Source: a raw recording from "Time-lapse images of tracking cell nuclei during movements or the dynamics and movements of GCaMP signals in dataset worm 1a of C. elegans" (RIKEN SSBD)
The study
The deposit holds 3D time-lapse recordings of C. elegans for following cell nuclei as they move and measuring their calcium signals. Two GCaMP recordings were available here, from different strains (KDK54165 and AML14); this is the AML14 one.

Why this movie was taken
It is one recording in that tracking collection, not chosen for a particular event. Live worm; no treatment or stimulus is recorded. Grey is GCaMP, brighter when calcium rises, but brightness also depends on expression, depth, bleaching and possible autofluorescence. Round spots are inferred to be neuronal nuclei, probably in the head; the record names no cells or body region. Each frame is a maximum projection of 21 slices 1.5 µm apart, so cells at different depths can overlap. 36 frames, 2.04 s apart, 0 to 71.4 s; about 0.32 µm per pixel; no printed clock or scale bar. Slices were probably registered by the depositors, which may hide some movement. Contrast is fixed, with gamma 0.55 and the brightest pixels clipped; bleaching is uncorrected. Stage, orientation, mounting and anaesthesia are unknown.

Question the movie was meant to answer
Can individual nuclei be followed over time, and do their positions or GCaMP brightness change?

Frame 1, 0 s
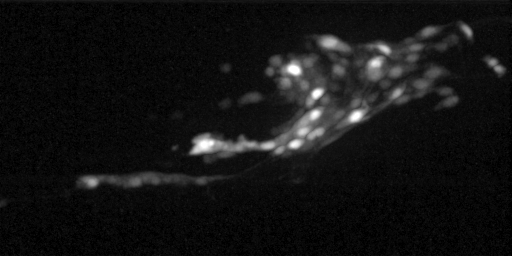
The head nervous system of a live worm is probably what we are looking at: neurons packed into ganglia around the pharynx and nerve ring, with ventral cells continuing toward the nerve cord. Strain AML14 is known from other work to carry nuclear-targeted GCaMP6s under the pan-neuronal rab-3 promoter, on an extrachromosomal array (PMC5436637). When a neuron depolarises, calcium enters through voltage-gated channels and spreads into the nucleus, where GCaMP binds it and brightens. In hippocampal neurons the nuclear envelope adds no measurable delay (PMC1950097); in any case, sampling every 2 s can catch slow changes but not fast events.

At this moment the neurons differ widely in brightness. A few nuclei in the rounded cluster and along the probable ventral ganglion saturate, while immediate neighbours are dim. That may reflect high calcium, but uneven expression, which is common with extrachromosomal arrays, or depth would look the same in one frame. The cells narrow into rows toward what is probably the nose, and two strands trail the opposite way, perhaps ventral-cord tissue. Faint fibres and hazy strands suggest some reporter lies outside nuclei, or some autofluorescence.

Following each nucleus will test whether these differences are fixed or fluctuate, and whether muscle contraction shifts the cells.

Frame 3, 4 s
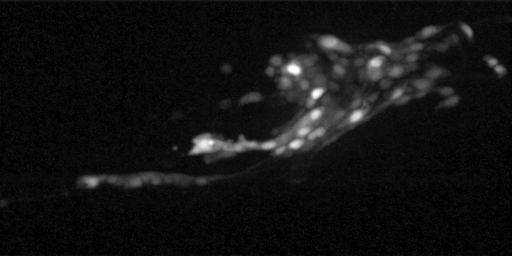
The bright neurons are probably losing calcium while the dim ones hold steady. The brightest ventral nucleus falls by at least a quarter in 4 s, the elongated nucleus on the far edge of the ganglion from the ventral row by about a third, and the brighter cell just beneath it by a fifth. The rest of the ventral row loses roughly 10 to 20%. In the rounded cluster, a moderately bright nucleus on the side toward the nose drops mostly within the first 2 s, and a small nucleus just noseward of the second very bright cell loses about two fifths.

The dimmest nuclei, including the small ones on the cluster's outer edge, barely change, so bleaching by an equal fraction in every cell is a poor explanation. Calcium-bound GCaMP absorbs more blue light and may bleach faster, which would also favour loss from bright cells. A fall over seconds fits channels closing after depolarisation, with pumps and exchangers clearing calcium and GCaMP releasing it slowly. What ended the activity is not visible.

The brightest cluster nucleus and the one below it look constant, but clipping would hide a fall. The nuclei keep their arrangement, so each can be followed; there is no sign of a strong head contraction, although registration may mask some movement.

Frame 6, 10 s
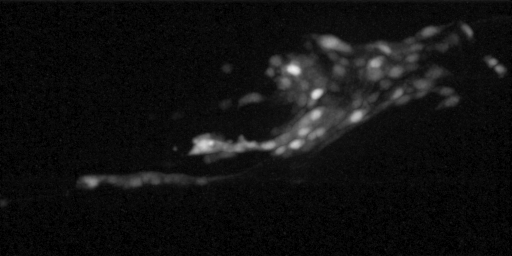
Most bright neurons probably continue to lose calcium, while one dim cell gains it. The gaining cell lies between the rounded cluster and the ventral row, beside the nucleus tucked beneath the second very bright cell. It begins to brighten at 6 s and by 8 to 10 s is about 1.7 times its level at 4 s. The tucked nucleus next to it declines steadily over the same seconds, with no pause. Opposite changes in neighbours cannot come from bleaching alone and would fit independent activity, with channels admitting calcium into one cell as it is cleared from another. A local change in depth or overlap could also do this, since these cells nearly touch, but the surrounding nuclei show no such jump.

The bright nucleus in the ganglion nearer the nose loses about a third of its signal from 4 to 10 s, and several ventral nuclei a fifth to a quarter, while the dimmest nuclei lose only a few percent. Falling calcium, or bleaching that hits calcium-bound reporter hardest, would both give this pattern. The two brightest nuclei around the cluster remain prominent but are dimming too as they come out of saturation. The arrangement of cells is preserved, with no visible head bend.

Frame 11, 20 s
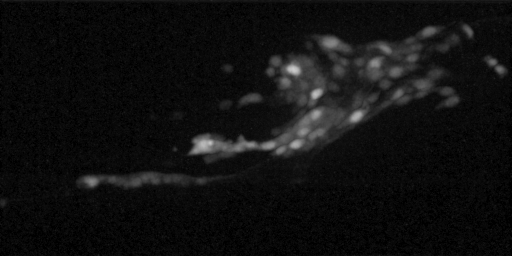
One small neuron stays active while most bright neurons continue to decline. The nucleus between the rounded cluster and the ventral row that brightened at 6 s holds its raised level from 10 to 20 s, losing only about a fifth. The cell beside it, beneath the second very bright nucleus, loses about 30%. A step up held for more than ten seconds is what sustained calcium entry would look like, although a partner cell or stimulus cannot be seen.

Elsewhere the loss remains uneven. From 10 to 20 s the bright nuclei of the cluster, the ventral row and the ganglion nearer the nose, and the large elongated cell opposite them, lose about a quarter to 30%; the brightest ventral nucleus loses about 14%, and the small nuclei on the cluster's outer edge about 10%. The trailing strands fade as well. Bleaching probably sets a shared floor of several percent, and diffuse background may mask some loss in dim cells. The extra loss in bright cells fits calcium settling toward rest, or faster bleaching of calcium-bound GCaMP; this one channel cannot separate them.

In the ganglion nearer the nose, the bright nucleus and the rounder cell touching it now fade by the same fraction, so nothing here singles out one of them. The arrangement is unchanged, with no visible head bend, so the nuclei remain traceable.

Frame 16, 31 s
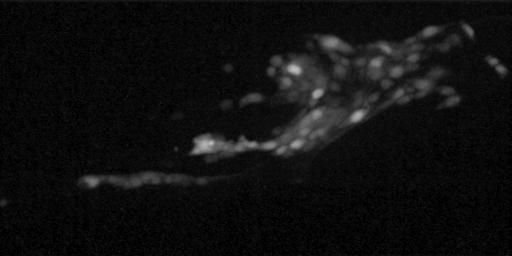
The small neuron between the rounded cluster and the ventral row switches off, while the other neurons show no clear new calcium rise. Its nucleus stays raised until about 24 s, then loses more than half its signal by 28 s and remains dim to 31 s. Its neighbours show no matching drop, so bleaching or a shift of the whole field cannot explain it. A raised state lasting about 20 s, with abrupt start and end, fits a sustained depolarisation in one cell, although a local depth change is not excluded.

The general decline continues but slows. Several ventral nuclei fade in small steps, including the paired nuclei deeper in the row, and they stand out less from the diffuse signal around them. Bleaching, calcium still settling toward rest, or both could cause this; autofluorescence in the haze would make the nuclei seem to sink into it.

The second bright nucleus at the cluster loses about a quarter from 20 to 31 s, the brightest cluster nucleus about 15%, and the brightest ventral nucleus only about 6%. Each has lost roughly half or more of its signal since the start, so their lead over dim neighbours has shrunk. Only part of that lead can be fixed, as from high expression.

The cells shift by about a micrometre at most and keep their order, with no visible head bend.

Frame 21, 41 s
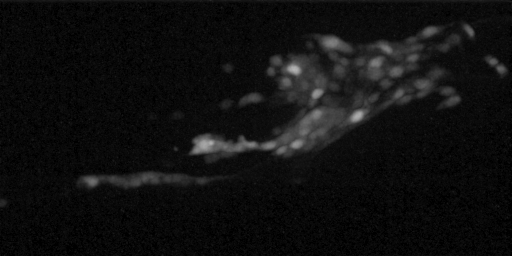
The neurons remain in a quiet state as far as this reporter shows: no nucleus makes a sustained rise between 31 and 41 s. The nucleus joining the rounded cluster to the ventral row dims a little further, and the small ventral nuclei sink slightly more into the surrounding haze, while the brightest ventral nucleus nearly holds its level. Such small, gradual losses still fit bleaching best, though a slow fall in calcium in individual cells cannot be excluded.

In other work, immobilised worms often show coordinated calcium swings lasting seconds to tens of seconds across motor-command neurons. Nothing that obvious appears here. The circuit may be resting or suppressed, for instance by anaesthetic, but swings in dim or overlapping cells could be lost in the projection.

The cells keep their order with almost no displacement, so body-wall muscle contraction is not visibly bending the head, although registration could hide small movements.

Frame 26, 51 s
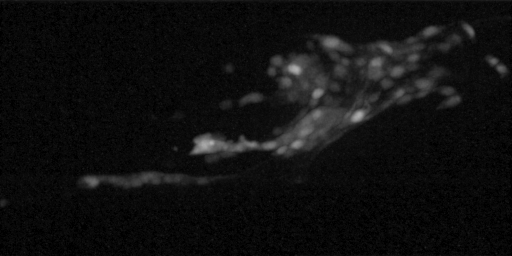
Calcium is probably rising in a few nerve processes and in one ventral-ganglion cell while most neuronal nuclei stay quiet. Thin fibres beside the brightest ventral nucleus, faint until 47 s, roughly double in brightness within one 2 s step and are distinct at 49 and 51 s. They run from around that cell across the gap toward the nerve-ring region, and a fainter strand emerges along the outer ventral edge. Over the same two frames an elongated cell deeper in the ventral row stops declining and gains about 20% at its nucleus, more along its flank.

The neighbouring nuclei keep their places and mostly hold or dim slightly, so bleaching cannot explain the gain. If some GCaMP escapes nuclear targeting, calcium entering through channels in these neurites would light them directly.

The brightest ventral nucleus holds its level, and the frames do not show whether the fibres belong to it, to the elongated cell or to another neuron. A small tilt or depth shift bringing fibres into the imaged volume remains possible, although the projection makes simple defocus less likely. The quiet state I described at 41 s therefore still fits most nuclei, but not the elongated ventral cell or these processes.

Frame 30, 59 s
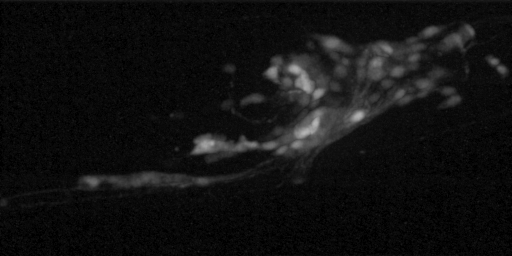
Several neurons are now going through a strong calcium rise, spread over a few seconds, that reaches into their processes. The fibres I described at 51 s weaken by 53 s, so that signal was brief, but the elongated ventral-ganglion cell keeps its small gain through 55 s and then jumps by about 40% at 57 s. At 57 s a band inside the rounded cluster also begins to brighten, and fibres leaving the ganglion reappear. By 59 s the ventral cell and its neighbour are far brighter, the band in the cluster has more than doubled again, and a cell on the cluster's outer edge has more than tripled in one step. A patch near the nose brightens as well, and thin neurites light up along the probable ventral cord and behind the cluster.

Voltage-gated channels have probably opened across connected or commonly driven neurons, with GCaMP outside the nuclei reporting the entry; the irregular bright outlines suggest cytoplasm. Many nuclei, including the brightest ventral one, barely change or move, which argues against a focus shift or illumination jump. Among the cell bodies visible here, the ventral cell leads and the outer-edge and nose cells follow, but this does not show that it drives them. The frames also cannot tell a command-circuit switch from an abnormal discharge.

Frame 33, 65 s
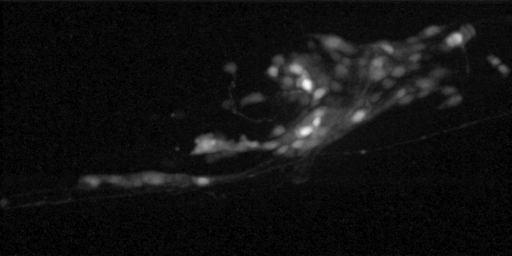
In the cells that fired, the calcium signal is now condensing from the whole cell body into the nucleus. At 59 s the cell on the rounded cluster's outer edge was broad and angular; by 63 s it has shrunk to a small round nucleus. Over the same seconds the bright area of the band inside the cluster falls from about 22 to 9 square micrometres, and the ventral-ganglion pair and the patch near the nose also resolve into compact nuclei. The larger of that pair and the nose nucleus brighten to 63 s and hold at 65 s, but the smaller partner peaks at 61 s and is already falling. Pumps and exchangers are probably clearing the thin cytoplasm, while nuclei, which hold most of the targeted reporter and have little clearance of their own, stay bright longer. This supports my reading of the outlines at 59 s as cytoplasmic.

Fibres crossing toward the nerve ring start to fade, consistent with quicker clearance in thin processes. Recruitment is not finished, though: a nucleus at the head end of the cord strand and a dim cell above the ventral row keep brightening, and a long beaded neurite running toward the nose, with its main bead just visible at 59 s, is drawn out by 61 s and persists. The crescent-shaped nucleus at the nose tip does the opposite, losing about two fifths since 59 s. Most other nuclei stay steady and in place, so a focus shift explains this poorly.

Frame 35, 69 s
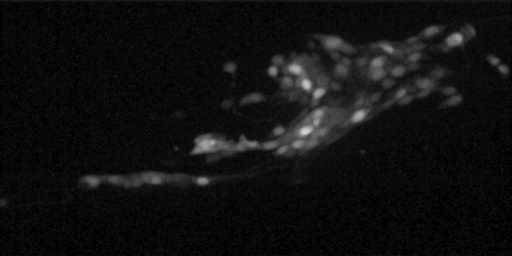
The calcium surge is now subsiding in most of the cells that fired, and neurites fall back toward background faster than nuclei. The long beaded neurite running toward the nose is weaker at 67 s and almost gone by 69 s, leaving only its brightest bead faintly visible. Fine fibres along the probable cord, the looping process behind the rounded cluster and the remaining fibres toward the nerve ring fade over the same frames.

The recruited nuclei inside the cluster and in the ventral ganglion also dim but remain clear. Channels have probably closed while pumps and exchangers clear calcium, quickest in thin processes with much membrane per volume. Neurites also hold little reporter, so they would drop below detection sooner anyway.

A few small nuclei lag behind. The isolated nucleus at the end of the looping process keeps brightening to 67 to 69 s, to more than twice its level before the surge, although the process itself is fading. A nucleus in the middle of the cord strand also climbs to more than twice its earlier level. These cells may have been recruited late, or their nuclei may fill slowly after calcium enters their processes.

The brightest ventral nucleus and the one joining the cluster to the ventral row nearly hold, and the cells keep their places, so bleaching or defocus alone explains this selective pattern poorly.

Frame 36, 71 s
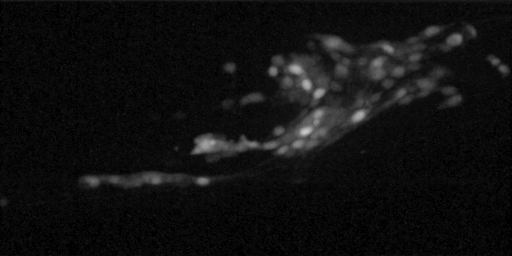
Most recruited neurons are still returning toward rest as the recording ends. The large nucleus near the nose loses the most, about 40% in one 2 s step, while the recruited nucleus inside the rounded cluster loses about a fifth, the one in the ventral ganglion about a tenth, and the brightest ventral nucleus holds. The nucleus in the middle of the cord strand, which joined late, stays at its highest level, and the isolated nucleus at the end of the looping process has only just begun to fall. That uneven behaviour is too selective for bleaching. It probably reflects differences in when each cell's channels closed and how fast its pumps clear calcium, with GCaMP's own slow unbinding adding to the delay.

The crescent-shaped nucleus touching the nose cell is a thin crescent again because the striped signal between the two has faded; its own brightness remains at about half of what it was before the surge.

The looping process behind the cluster is now essentially lost, and the last bead of the long neurite is barely detectable, so neurite calcium is probably near baseline before nuclear calcium is.

The cells keep their arrangement and remain traceable. The movie thus catches one widespread surge, but ends before nuclear recovery is complete, and its trigger and any repetition remain unknown.

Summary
Neurons in what is probably the head fire by admitting calcium through voltage-gated channels; GCaMP reports it mainly in nuclei. From 0 to 20 s the bright nuclei lost about half their signal while the dimmest barely changed, and the decline then slowed through 41 s. Bleaching probably explains a shared part; falling calcium, or faster bleaching of calcium-bound GCaMP, may explain the rest. One small nucleus beneath the rounded cluster switched on at 6 s and off between 24 and 28 s. Fibres near the brightest ventral nucleus brightened briefly at 49 to 51 s, as an elongated ventral-ganglion cell began a small rise. That cell jumped at 57 s together with a band in the cluster; by 59 s an outer-edge cell, a patch near the nose and neurites along the probable cord had joined. By 63 to 65 s the signals had condensed into nuclei, while a crescent-shaped nose-tip nucleus dimmed. From 65 to 71 s neurites faded first and most nuclei more slowly, though a few small nuclei rose until 67 to 69 s. Several recruited nuclei were still bright at the end. The trigger is unknown.

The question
The movie answers it partly. Well-separated nuclei can be followed: the brightest ventral nucleus, the outer cluster cells and the nuclei near the nose keep their order from 0 to 71 s, with shifts of only about a micrometre, though registration may hide movement. Crowded or dim nuclei overlap in projection and cannot all be traced confidently. Brightness clearly changes. The 0, 20 and 41 s frames show decline, which bleaching confounds; 57 to 65 s show selective rises while many neighbours stay steady and one nucleus falls, and 71 s shows partial recovery. Those rises are best read as calcium, but cell identities and calibrated calcium levels are not available.

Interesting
1. The cells bright at 0 s and those in the surge partly overlap. The strongest ventral and cluster responders sit where nuclei had dimmed to about 30 to 40% of their starting level, and they then exceeded that start. The outer-edge, nose and cord-head responders began dim, and the brightest ventral and cluster nuclei did not join. With one nose-tip nucleus falling by about half, this could be a switch between network states, as between forward and reversal circuits in other work. Confidence is low. Longer recordings in a strain with neuron identity colours would test it; the nuclear tagRFP that AML14 also carries (PMC5436637) would give a calcium-insensitive reference.

2. Neurites and cell outlines lit up despite a reporter expected to be nuclear, and neurites faded before nuclei. Some GCaMP probably escapes nuclear targeting, and cytoplasm probably clears faster. Confidence is moderate; low neurite signal could exaggerate the difference, and in hippocampal neurons the nuclear envelope does not measurably delay calcium (PMC1950097). Imaging faster with separate nuclear and cytoplasmic indicators in one neuron would test it.

3. The steepest, uneven dimming came in the first 20 s, and among the brighter nuclei those that dimmed most tended to rise most in the surge. That fits neurons relaxing from activity evoked by the imaging light's onset; blue light raises calcium in AVG through LITE-1 (PMC12135013). Confidence is low, since bleaching is often fastest early and overlap with bright neighbours adds to some of the rises. Repeating in lite-1 mutants, with varied light intensity and a reference fluorophore, would help.

